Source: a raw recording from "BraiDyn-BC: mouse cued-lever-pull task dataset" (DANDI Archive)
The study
The dataset pairs wide-field calcium imaging of mouse dorsal cortex with behavioural measurements while 25 water-restricted, head-fixed mice learn, over 15 sessions, to pull a lever with the right forelimb within 1 s of a tone and hold it for water.

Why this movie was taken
It is one excerpt of many, not chosen for its content. Awake male VG1-GC#117 (VGluT1-Cre::Ai162, 201 days old), training day 7. GCaMP6s in excitatory neurons, seen through the intact skull, reports population calcium, not single cells. Olfactory bulbs at top, visual cortex at bottom, left hemisphere on the left. Left panel: blue-excited fluorescence, fixed contrast. Right panel: blue minus violet dF/F against each pixel's 25th percentile in the clip, -5.6% (black) to +24.3% (white); some blood-flow signal remains on vessels. 199 frames, 0-59.4 s, each averaging 9 raw frames (about 0.3 s), so faster events blur. Spatial scale not recorded. Tones (0.2 s): 3.8 s (pull too short), 21.6 s (successful; water 22.1 s), 57.1 s (missed). Many other pulls occur without a tone, e.g. 12.1-12.9, 16.5-17.5, 30.9-32.0, 35.7-37.1, 40.1-41.2 and 48.4-49.4 s; licks accompany many pulls.

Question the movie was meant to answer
How, if at all, does activity across dorsal cortex relate in place and time to tones, lever pulls, licking, water and body movement?

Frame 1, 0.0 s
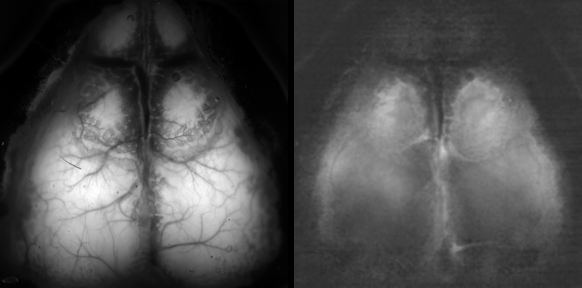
The excitatory neurons of dorsal cortex are already widely active before any tone because the mouse is pulling the lever (0.0-0.4 s) and licking (0.0-0.3 s) as the movie opens. The two hemispheres lie either side of the superior sagittal sinus, with olfactory bulbs in front, then frontal motor cortex, somatosensory cortex toward the sides, and retrosplenial and visual cortex behind. When these glutamatergic cells fire, calcium enters through voltage-gated channels and binds GCaMP6s. Its slow decay, and the summing of cell bodies and neuropil through bone, make each patch a population average. In other work, motor cortex sends forelimb and licking commands, somatosensory cortex receives the resulting touch and limb feedback, and movement or arousal raises activity widely. The experiment asks which of these signals follow the tone, pull, lick or water in a half-trained mouse.

Now, dF/F is 10-14% over both frontal areas and along the lateral cortex, probably face and mouth territory, while posterior cortex sits nearer its baseline. Left frontal and left medial somatosensory cortex are slightly stronger than their right counterparts; that side serves the right forelimb, but one frame cannot separate limb from mouth. The sharp signal along the sinus and its tributary veins is vascular, most likely a residual blood-volume change or slight brain movement, not neural firing.

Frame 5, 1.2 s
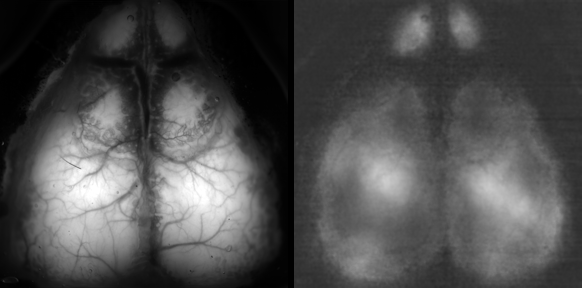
Cortical activity shifts from frontal to somatosensory cortex, and the olfactory bulbs become active, as the opening pull and licks end (0.3-0.4 s) and before any tone. Excitatory cells in left medial somatosensory cortex strengthen first, peaking near 18-19% at 0.6-0.9 s, after lever and tongue have stopped. Their right counterparts catch up by 0.9 s and form a band reaching back and sideways, probably across trunk and posterior whisker territory. Frontal dF/F falls mainly after 0.6 s as calcium clears, so the frontal neurons have probably reduced their firing. The left lead would suit right-forelimb feedback or lever release, but the nearly bilateral pattern fits whole-body movement or whisking feedback as well.

Both bulbs rise sharply between 0.6 and 0.9 s, and posterior visual cortex climbs from about 3% to 8-12%, left stronger. Mitral and tufted cells, the bulb's glutamatergic output neurons, are likely contributors, perhaps driven by a sniffing bout; breathing was not reported. The sinus signal more than halves within 0.3 s, fast for blood volume, so brain motion may have contributed to it.

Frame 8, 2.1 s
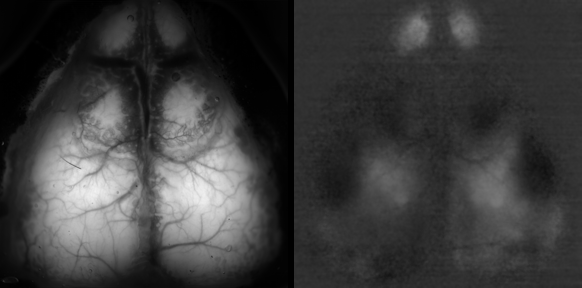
Most of dorsal cortex quiets before the first tone, while the olfactory bulbs stay active. The medial somatosensory neurons on both sides fade progressively after 1.2 s, but their patches outlast much of the surrounding signal. A gradual fall over about a second fits reduced firing plus slow GCaMP6s decay, so the lingering glow need not mean continued spiking. The left posterior patch, probably in lateral visual cortex, holds until 1.5 s and is nearly gone by 2.1 s.

Frontal cortex drops below its baseline by 1.8 s and partly recovers by 2.1 s, while lateral somatosensory cortex, probably whisker and face territory, darkens on both sides, more deeply on the right. Less firing as whisking or orofacial movement stops could explain this; incompletely corrected blood-volume increase after the earlier activity may contribute, as faint vessel outlines suggest. The bulbs' persistence shows their activity is not simply tied to the cortical wave, perhaps reflecting continued sniffing.

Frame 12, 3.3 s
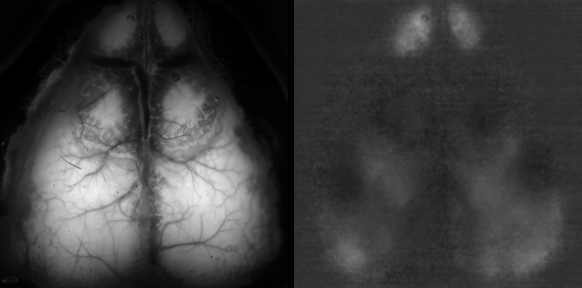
Excitatory activity revives weakly across posterior cortex and the olfactory bulbs before the tone, with no recorded pull or lick and little body movement. At 2.4 s dF/F rises by a few per cent in both hemispheres at once, far short of the 18% reached at 0.9 s. On the right, the strongest signal then shifts from medial somatosensory cortex backward and sideways by 2.7 s, probably toward posterior whisker or parietal territory. As this band fades, a compact patch in left posterolateral cortex stands out at 3.0-3.3 s, with a weaker rim on the right, both probably in visual areas. Recruitment through cortico-cortical connections could produce this, as could a shared thalamic or arousal drive; an unrecorded whisk also remains possible.

Lateral somatosensory cortex loses its dip at 2.4-2.7 s and regains it by 3.3 s, while frontal cortex dips slightly again near 3.0 s. Such quick reversals weaken slow blood volume as the main cause and favour changing firing. The bulbs rise in the same frame as cortex, from about 6% to 10%, and fall with it after 2.7 s, so here they share its drive, perhaps arousal with sniffing.

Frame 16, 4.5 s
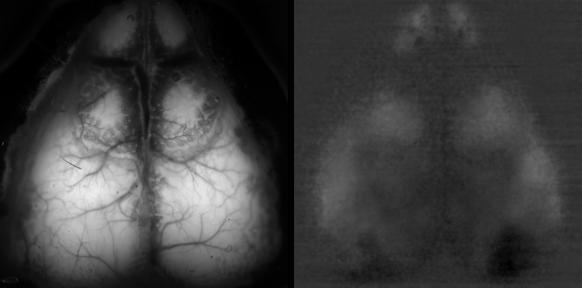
Excitatory activity moves from medial and posterior cortex to frontal and lateral cortex in the interval between the first tone (3.8 s) and the mouse's too-short pull (4.7 s). The medial somatosensory and parietal bands fade, and a patch in right lateral somatosensory cortex, where dF/F had dipped at 3.3 s, emerges around 3.9 s and reaches about 4% by 4.2 s. By 4.5 s both frontal motor areas and both lateral margins are active at 2-5%. This rise begins before the lever moves and before the first lick contact (4.9 s), so it cannot be lever or lick feedback; a sound-triggered preparation, early whisker or jaw movement, or auditory input are candidates. It is bilateral, led from the right, and so does not isolate a right-forelimb command, which should favour left cortex. The right lateral patch starts too close to the tone for one trial to tie it to the sound.

Posterolateral visual areas fall below baseline on both sides, more deeply on the right, darkest near 4.2 s. Firing there probably drops, perhaps through local inhibition, with some haemodynamic contribution; the decline begins by 3.6 s, so the tone may not have started it. Bulb signal wanes across the interval, perhaps as sniffing changes.

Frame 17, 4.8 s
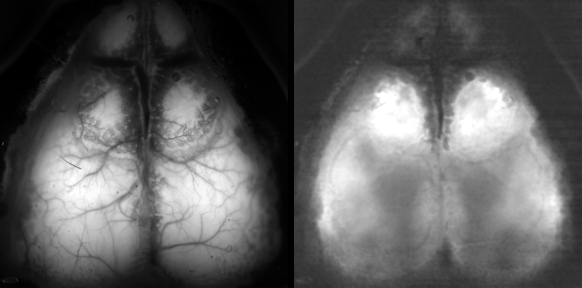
Excitatory neurons across dorsal cortex fire together in a large burst as the mouse finally pulls (4.7-5.3 s) and licks (4.9-5.1 s), about 1 s after the tone. The frontal motor areas lead: at 2-3% at 4.5 s, they exceed 20% and reach the display ceiling within one 0.3 s frame. Both lateral margins, probably whisker, face and mouth territory, rise almost as steeply, and medial retrosplenial cortex rises moderately. So fast an increase fits synchronized spiking and calcium entry better than slow blood-volume change, though brain motion may sharpen vessel edges.

The burst has structure: two islands, probably hindlimb and trunk somatosensory cortex with adjoining parietal cortex, rise only to about half the frontal level, and right visual cortex recovers from its dip but stays weaker than its surroundings. The coincidence with pull onset points to forelimb and orofacial commands, with sensory feedback and arousal; because the frontal rise began before the lever moved, part of it is probably preparation. The larger saturated patch in left frontal cortex could include a right-forelimb command, but clipping prevents a firm comparison. Reward cannot explain the burst, since the pull failed. The bulbs barely change, again apart from cortex.

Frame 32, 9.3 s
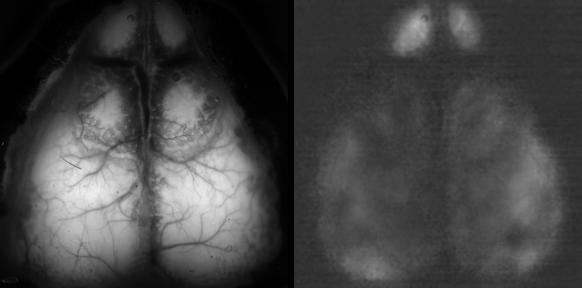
Excitatory activity passes from the motor and lateral areas to medial somatosensory and parietal cortex while the mouse makes brief extra pulls without licking (5.8, 6.2, 7.1 and 8.2 s), then dies away. Frontal signal falls from above 20% at 4.8 s to about half by 5.4 s and near baseline by 6.3 s, so firing there probably dropped soon after the first pull and licks and left calcium to clear. By 6.3 s the two islands that joined the burst least are the strongest cortical patches, with both posterior visual areas at 16-18%. The islands stay at 15-23% until 8.4 s, right stronger and highest near 7.2 s, so they need renewed firing, not just slow GCaMP6s decay.

The repeated lever and body movement, high on the load sensor from 4 to 8 s, can supply it as limb and postural feedback. Frontal cortex hardly responds to these pulls, which suggests that its burst belonged to licking or to starting the action. Lateral cortex stays at a modest 4-7%. By 9.3 s the islands have faded as body movement subsides, leaving weak lateral and posterior activity.

The bulbs recover to about 6% by 5.7 s, fluctuate, and peak near 10% at 9.0 s as cortex quiets, perhaps through altered breathing.

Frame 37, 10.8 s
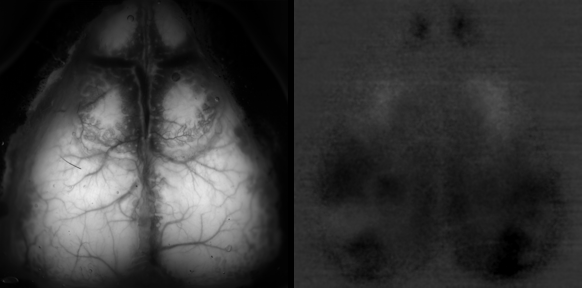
Excitatory activity across most of dorsal cortex sinks into a trough, in sequence, as the mouse holds still with no tone, pull or lick. The load sensor drops from about twice the session average at 6-8 s to 0.6 and then 0.3. Medial sensorimotor cortex, probably limb territory, falls first on both sides and is darkest near 9.9-10.2 s. The lateral whisker and face areas follow by 10.2-10.5 s. The posterior visual patches outlast them to 9.9 s, then drop below baseline, most deeply on the right. Loss of movement feedback and lower arousal are the likeliest causes; the staggered order shows that areas do not fall silent together, but not that quiet spreads from one to the next. Delayed blood volume may deepen the trough. Since baseline is each pixel's 25th percentile, a dip means unusually low activity, not silence.

The bulbs fall over the same second and dip by 10.5 s, so they now quiet with cortex, perhaps as sniffing slows. As medial cortex partly recovers, anterolateral frontal cortex rises weakly (about 2%) on both sides. Visual dips and bulb decline also preceded the 4.8 s burst, so this may be a preparatory state that needs no tone, though that is a guess and lateral cortex remains low this time.

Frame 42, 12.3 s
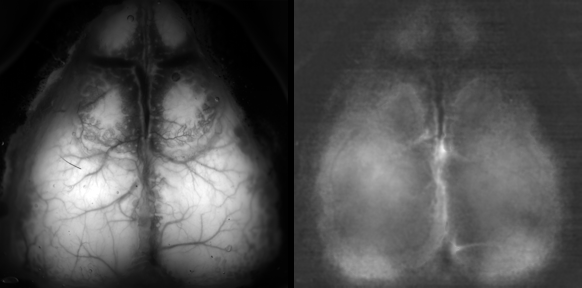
Excitatory cortex recovers from its trough in stages, then activates widely as the mouse makes an untoned pull (from 12.1 s). Right posterior visual cortex recovers first, by 11.4 s, while its left counterpart stays deeply below baseline until about 11.7 s. Both lateral somatosensory areas rise by 12.0 s, and nearly all of dorsal cortex by 12.3 s. The 0.3 s averaging cannot say whether the 12.0 s rise precedes the pull or accompanies its start.

The strongest somatosensory patch is on the left, as expected for right-forelimb touch and limb feedback, but whisking, posture or licking probably contribute to the bilateral rise. Frontal cortex rises only modestly and does not lead, unlike at 4.8 s, so a pull need not evoke a large frontal burst.

The bulbs jump from a dip to above baseline between 12.0 and 12.3 s, perhaps with a sniff. The equally abrupt sinus and vein signal suggests brain motion or blood flow, which may inflate the nearby medial signal. The preceding visual and bulb dips again fit a preparatory state, though two cases are weak evidence.

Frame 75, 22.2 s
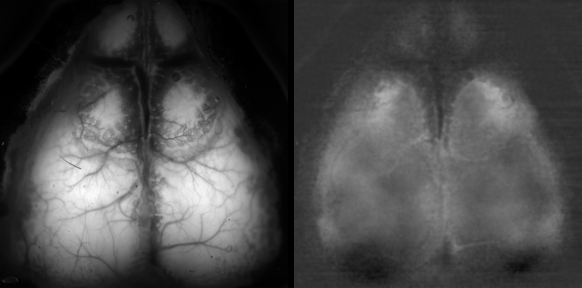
Excitatory cortex goes through two troughs and an untoned pull, then reactivates around the rewarded trial. After a trough near 15 s, the pull at 16.5-17.5 s with licks (16.6-16.9 s) drives left lateral and then left medial somatosensory cortex to about 22% at 17.4-17.7 s, consistent with right-forelimb feedback or lever release. As cortex fades, the bulbs brighten to about 17% at 18.9 s, so they follow about a second behind, perhaps sniffing. Bulbs and most of cortex then sink below baseline by 20.4 s, visual cortex most deeply.

Anterolateral frontal cortex rises on both sides to 8-9% at 21.0 s, before the tone (21.6 s), so the tone did not start it. A right lateral somatosensory patch joins at 21.3 s, again without a tone. No pull or lick is recorded yet; preparation or small jaw movements could be responsible, since in other work tongue-jaw motor cortex just before a stimulus predicts lick direction and helps drive small preparatory jaw movements (PMC6859494).

Frontal activity partly fades at the tone, then strengthens at 21.9 s, at or just before the pull (22.1 s), and spreads by 22.2 s while visual cortex partly recovers. Tone, pull, licking and water (22.1 s) overlap too closely to separate, and no left forelimb focus stands out as this pull begins.

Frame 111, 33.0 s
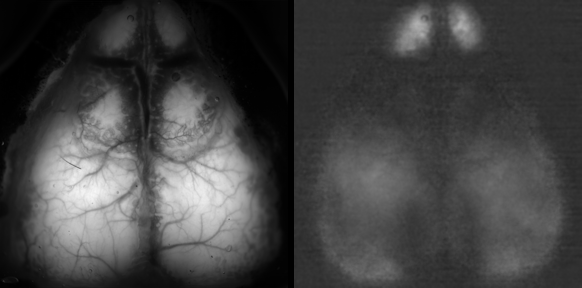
Excitatory cortex responds strongly to the rewarded pull and then repeats its cycle around two untoned pulls. While the mouse holds the lever (22.1-24.1 s) and licks (22.2-23.9 s), anterolateral frontal cortex reaches 20-22% at 22.5-22.8 s and declines as drinking continues. Medial somatosensory cortex instead climbs on both sides to 20-22% at 24.3 s, just after release, and visual cortex stays near baseline until then. The large frontal response could reflect vigorous licking, water or the longer hold.

Cortex then sinks, and a pull with licks at 27.3-27.9 s brings back frontal, lateral and medial activity, peaking at 27.9-28.5 s on both sides. By 30.3 s cortex and bulbs have quieted, visual cortex most deeply. Frontal cortex is below baseline just before both this pull and the next (30.9-32.0 s, licks 31.0-31.4 s), so sustained frontal activation need not precede a pull, which weakens that part of the preparatory-state idea.

At the second, left medial somatosensory cortex outstrips the right (18% against 12% at 31.8 s) and stays strong at 32.4 s. This fits right-forelimb touch and limb feedback, including lever release, though the 27.3 s pull shows no such bias; posture or whisking could contribute. The bulbs peak after or with medial cortex each time, and remain bright at 33.0 s.

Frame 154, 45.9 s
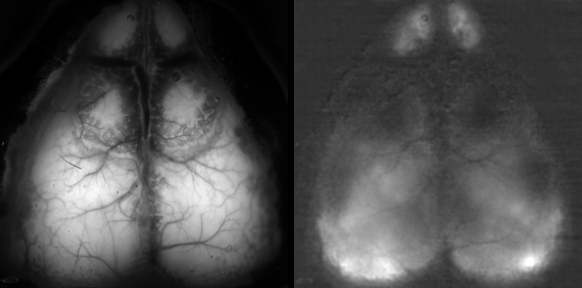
Excitatory activity moves from frontal and lateral cortex into medial somatosensory cortex, then into posterior visual cortex, while the mouse keeps working the lever. An untoned pull with licks (35.7-37.1 s) first drives left somatosensory cortex to 20% against 14% on the right, and a trough follows at 39.0 s. The next pull (40.1-41.2 s, licks 40.3-40.8 s) raises anterolateral frontal and lateral cortex to a peak at 41.1 s.

Short pulls without licks then follow (41.8-42.3, 42.9-43.1, 44.4 and 44.8-45.0 s), and body movement reaches its highest level of the movie. Anterolateral frontal signal has fallen to about 1% by 42.6 s, yet the left medial somatosensory-parietal focus holds 20-24% and peaks near 43.2 s, with a weaker right band reaching posterolaterally. Renewed forelimb and postural feedback from these movements explains the long plateau better than slow GCaMP6s decay. The missing frontal response repeats the lick-free pulls at 5.8-8.2 s, so frontal activity seems tied more to licking than to moving the lever.

As the focus fades, visual areas on both sides rise from 44.1 s to about 45.3 s, left stronger overall, the right most sharply at a lateral spot. The rise coincides with the last short pulls; eye movement, arousal or cortico-cortical spread could be responsible. The bulbs also peak near 43.2 s, then only partly decline.

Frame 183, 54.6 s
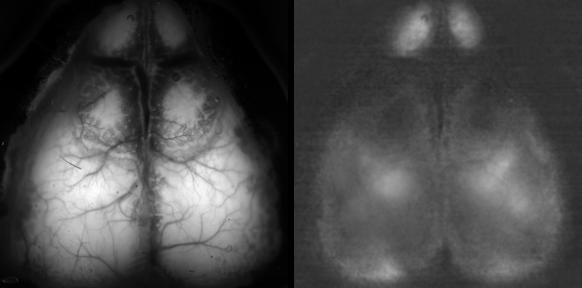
Excitatory cortex runs through the cycle twice around untoned pulls, but this time visual cortex is spared in the trough. Before the first pull (48.4-49.4 s), from about 46.8 s, frontal cortex rises weakly to 3-5% and left lateral cortex to about 8%, while the bulbs sink to their lowest level (47.4 s), a clear separation of bulb from cortex. With the pull and licks (48.5-48.9 s), frontal and lateral areas peak at 49.2 s and medial somatosensory cortex at 49.5 s on both sides. Medial signal collapses by 50.7 s, and lateral somatosensory cortex, probably whisker and face territory, sinks deepest near 51.3 s, perhaps as whisking stops. Posterior visual patches stay weakly above baseline, so a visual dip is not a fixed part of the trough, which weakens its role in my proposed preparatory state.

Cortex stirs weakly at 52.5-52.8 s, strongest along the midline, and activates broadly at 53.1-53.4 s as the mouse pulls (53.0-53.7 s) and licks (53.1-53.6 s); the brief sinus signal suggests motion or blood flow. Frontal and lateral areas peak by about 53.7 s and then fade, leaving bilateral medial foci at 54.6 s with no left bias.

The bulbs reach their trough and their peak about half a second after cortex, perhaps because breathing changes with the same arousal or movement state.

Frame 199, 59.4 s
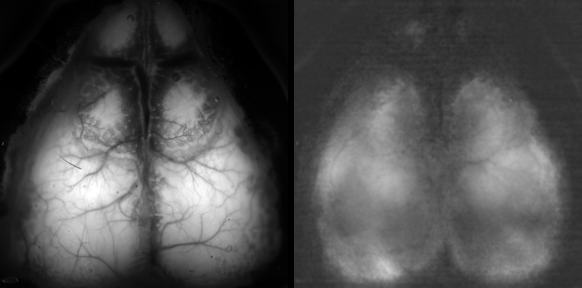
Excitatory cortex falls into its deepest, broadest trough as the missed tone sounds (57.1 s), and reactivates strongly only with a late pull at 58.8-59.4 s. The medial somatosensory foci collapse by 55.5 s. Visual cortex sinks next, darkest at about 56-57 s, so its dip returns here but varies between cycles. By about 57.0 s frontal and lateral somatosensory cortex are also well below baseline, and body movement is among its lowest. The mouse is probably disengaged or at rest when the tone arrives. Low frontal readiness could explain the miss, but frontal cortex was just as low before the untoned pulls at 27.3 and 30.9 s, so it does not by itself prevent pulling.

Between 57.0 and 57.6 s a small left posterior visual spot lights up, by 57.9 s frontal cortex weakly recovers and a right lateral somatosensory patch appears, joined by the left by 58.5 s. A similar right-sided lead followed the first tone, but it also appeared at 21.3 s before a tone, so sound need not cause it. From 58.8 s frontal, lateral and medial somatosensory areas rise together as the mouse pulls and licks (58.9-59.3 s), 1.7 s after the tone and too late to count. Pull and lick thus accompany the strong reactivation, and water played no part. The bulbs fade, dip at 57.9-58.5 s and barely recover, perhaps with altered sniffing.

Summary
Excitatory neurons of dorsal cortex switch together between active and quiet states, and every strong activation in this minute accompanies a bout of lever pulling with licking; GCaMP6s reports these as slow population waves. The movie opens during a pull and licks, and activity shifts from frontal to somatosensory cortex by 1.2 s. After the first tone (3.8 s), frontal and lateral areas burst at 4.8 s with the pull and licks; medial somatosensory-parietal cortex then stayed active until 8.4 s through brief extra pulls. A broad trough followed, near 10 s, as the mouse stilled.

Twelve bouts begin 3.6-8.3 s apart, including those at 0, 27.3, 53.0 and 58.8 s, and each brings broad cortical activity. Only weaker changes occur without a pull or lick, such as the posterior revival at 2.4 s and the frontal rise at 21.0 s. The longest episode, from 40 s, included repeated lick-free pulls and ended in visual cortex by 45.9 s. The missed tone (57.1 s) met the deepest trough, and cortex reactivated with a late pull. The olfactory bulbs usually peaked with medial cortex or up to about 2 s after it. Blood flow and slight brain motion probably contribute, especially near the sinus.

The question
The movie answers this in large part. Pulls and licks usually start together, and activity then rises steeply within about 0.3 s. They separate when the mouse pulls without licking (5.8-8.2 and 41.8-45.0 s): anterolateral frontal cortex averages about 2%, against 11% during licking, while medial somatosensory cortex holds about 19%. A resting session of the same mouse shows the same split. Frontal activity therefore follows licking or the start of an action, and medial activity follows continued limb and body movement. In another mouse, licks without a recorded pull raised both, so the medial response is not specific to the lever.

Body movement, in 2 s bins, tracks medial (rank correlation 0.87) and lateral somatosensory cortex (0.83) more closely than anterolateral frontal cortex (0.59). Activity is largely bilateral; left medial cortex is clearly stronger in seven of twelve bouts, as right-forelimb feedback predicts, though not uniquely.

Tones do not reliably evoke broad activity: frontal cortex rose before the rewarded tone (21.0 s), and the missed tone drew only small, local changes within about 1 s. After the first tone a weak rise preceded the pull, on one trial. Water cannot be separated from pull and licking at 22.2 s. All this is correlation, not cause.

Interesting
1. Lick-free pulls leave anterolateral frontal cortex quiet, although the lever moves. This region may command the tongue and jaw rather than the forelimb; in other work tongue-jaw motor cortex is needed for contralateral licking (PMC6859494). I am fairly sure of the split, less of its cause, since these pulls are short and follow earlier ones. Compare long pulls with and without a water spout, with jaw video.

2. Activity runs in a sequence: in ten of ten measurable bouts anterolateral frontal cortex peaks first, medial somatosensory cortex 0.3-2.1 s later, and the bulbs usually last. Feedback from posture and a change in sniffing could follow the action; bulb output neurons are known to lock to the sniff rhythm (PMC7378796). The order is clear; its cause is a guess. Record respiration and pupil size, and block the nostrils.

3. Troughs precede many activations, and outcome might depend on when the tone arrives: frontal cortex was active before success (21.0 s) and low at the miss (57.0 s). Confidence is low, with one trial each, and untoned pulls at 27.3 and 30.9 s began from low frontal activity. Deliver tones triggered by frontal dF/F and compare miss rates, controlling for movement.

